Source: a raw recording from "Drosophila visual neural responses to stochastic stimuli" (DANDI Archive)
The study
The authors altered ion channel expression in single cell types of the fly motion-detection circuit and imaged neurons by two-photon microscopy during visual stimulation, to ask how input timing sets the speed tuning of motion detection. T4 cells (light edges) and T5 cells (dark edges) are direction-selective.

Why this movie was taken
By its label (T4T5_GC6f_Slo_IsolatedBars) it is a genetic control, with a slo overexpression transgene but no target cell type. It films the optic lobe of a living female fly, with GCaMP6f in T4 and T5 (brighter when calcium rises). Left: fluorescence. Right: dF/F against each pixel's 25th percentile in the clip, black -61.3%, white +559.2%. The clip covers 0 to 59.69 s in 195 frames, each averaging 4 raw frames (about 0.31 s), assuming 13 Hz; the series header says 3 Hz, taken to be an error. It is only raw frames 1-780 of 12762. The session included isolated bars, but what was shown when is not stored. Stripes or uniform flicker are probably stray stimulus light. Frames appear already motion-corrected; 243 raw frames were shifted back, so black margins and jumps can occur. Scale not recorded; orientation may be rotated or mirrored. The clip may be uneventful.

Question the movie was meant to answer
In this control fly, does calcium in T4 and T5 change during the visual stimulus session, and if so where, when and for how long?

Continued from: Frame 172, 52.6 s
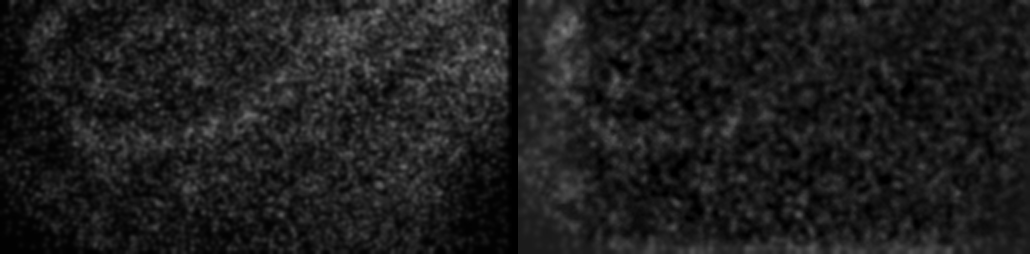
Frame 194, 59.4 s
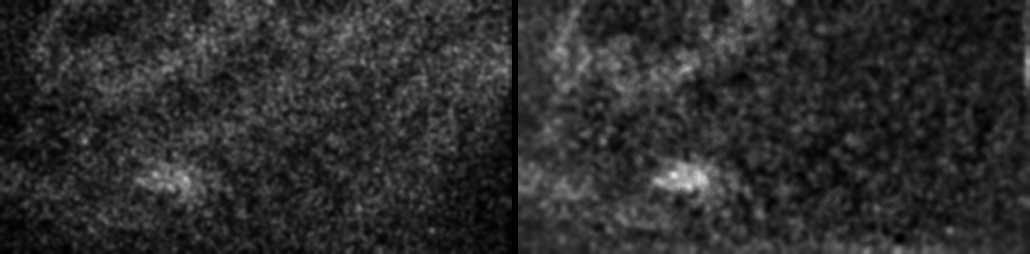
T4/T5 neuropil rests for about five seconds, then probably begins another set of local calcium rises as the clip ends. Through 57.2 s the diagonal band and its marginal hook stay faintly visible without a strong dF/F rise, as resting processes would with stray light at its minimum. By 58.2 s a curved strand just below the band's lower end brightens in both GCaMP6f and dF/F. It gathers into a compact patch farther inward from 58.5 s, and that patch is intense by 59.4 s. A second group, a broad arc inside the band's curve, emerges from about 58.8 s and is clear at 59.4 s.

The resting band remains faintly visible in its usual place beneath the arc, and the tissue has not shifted. The arc is therefore newly raised signal and not the band displaced, though a small focal change is not excluded.

The strand, inward patch and then upper arc repeat the sites and order of the response from 8.9 to 10.8 s. The even stray light starts to climb again just before, as it did then. The same stimulus has probably returned and driven the same processes, perhaps as an edge swept neighbouring columns.

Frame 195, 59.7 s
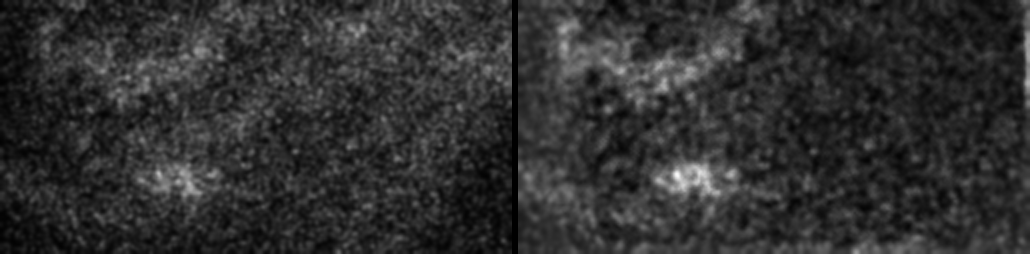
The active groups of T4/T5 processes probably still hold raised calcium as the clip ends. The inward patch keeps its place and stays bright in both GCaMP6f and dF/F, but it is wider and more broken up. The arc inside the band's curve brightens further and becomes more continuous. The band itself is unmoved at its resting level below it, so the arc is probably another recruited group and not resting tissue refocused. The two together match the pair seen near 10.5 s.

Over the minute, this control fly shows probable local calcium rises near 9, 12, 13.5, 22.5, 24, 25, 33, 34, 36, 48 and 58 s, mostly lasting one to three seconds. Nearly all fall while the even stray light is rising or falling, and the neuropil is quiet when that light is steady, near 0 to 8, 17 to 20, 28 to 32, 38 to 45 and 51 to 57 s. That pattern is expected if edges sweep the screen and each local group answers as its part of visual space is crossed. Without the stimulus record, neither the stimulus's form nor direction selectivity can be established.

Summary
T4 and T5 neurons are known to compare differently timed inputs from neighbouring points in visual space, depolarize when the order is preferred, and admit calcium, which GCaMP6f reports with a lag. With no driver for the slo transgene, this circuit should be near wild type.

The neuropil is mostly at rest, with local, probable calcium rises in different groups of processes. After about eight quiet seconds, two groups brighten in turn (8.6–12.3 s), then a compact marginal group (12.0–12.6 s). Two lobes near the upper end of the diagonal band give a very strong response (13.5 to about 16.6 s). Groups across the neuropil respond at 22.5–24.6 s, activity moves along the band at 24.3–27 s, and the band gives its most extensive rise at 32.6–34 s. An oblique group follows at 33.8–36 s and a weak one to 37.5 s. After another rest, a broad rise appears at 47.7–50 s, and a last set starts near 58 s and is still present at the end.

The whole field also brightens and dims evenly, including the nearly unlabelled corner: up from about 8 to 14 s, down from 20 to 28 s, up from 32 to 35 s, down from 45 to 51 s and up again from 57 s. It lifts dF/F by 50–75% everywhere at its height. It is probably stray stimulus light and not a general calcium rise.

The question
Largely answered. Calcium in labelled T4/T5 processes probably changes, locally and mostly for one to three seconds, and almost only while the stray light is changing. The best evidence is the pair of lobes near the upper band, which decay in place after 14.8 s; the exchange between two groups at 22.5–24.3 s; the movement of activity along the band at 24.9–26.5 s; and the rise at 47.7–50 s, all with the tissue nearly still. The 34.5 s patch survives correction for displacement. In three other control flies the stray light changes at similar times, and local activity clusters in similar windows, so the responses are probably locked to a shared stimulus sequence. The frames cannot show which stimulus this was, separate T4 from T5, or test direction selectivity.

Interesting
1. The last sequence, a curved strand, then an inward patch, then an upper arc (58.2–59.7 s), repeats the sites and order of the first (8.9–10.8 s) about 49 s later, as the stray light starts to climb both times. Its spatial pattern matches that early episode far better than any other moment. The stimulus set has probably begun again and driven the same columns. I am fairly confident of the repeat, less of its cause. Test: align responses to the stimulus log.

2. Responses come both when the light rises (9–15, 33–35, 58 s) and when it falls (22.5–27, 48 s), partly at different sites. In other work T4 answers brightening edges and T5 darkening ones (PMC5582866), and recording sites have been sorted by their responses to light and dark edges (PMC10522332). Rising-light groups could be T4-dominated and falling-light groups T5-dominated; this is a guess, because the screen's content is unknown. Test: image T4-only and T5-only flies with the same sequence.

3. The two adjoining lobes rise and fall unequally: one leads at 13.5 s, the other overtakes it and outlasts it. They may be separate columns or layers driven at different times. I am fairly confident of the difference in timing, but not of its cause. Test: faster imaging of single T4 or T5 subtypes with moving edges.

The blanked strips are much wider than the tissue's measured movement, so they are poor evidence of brain motion. Real displacement is largest at 0.6–3.4 and 32–36.9 s. Axial shifts cannot be excluded; a calcium-insensitive marker would test them.

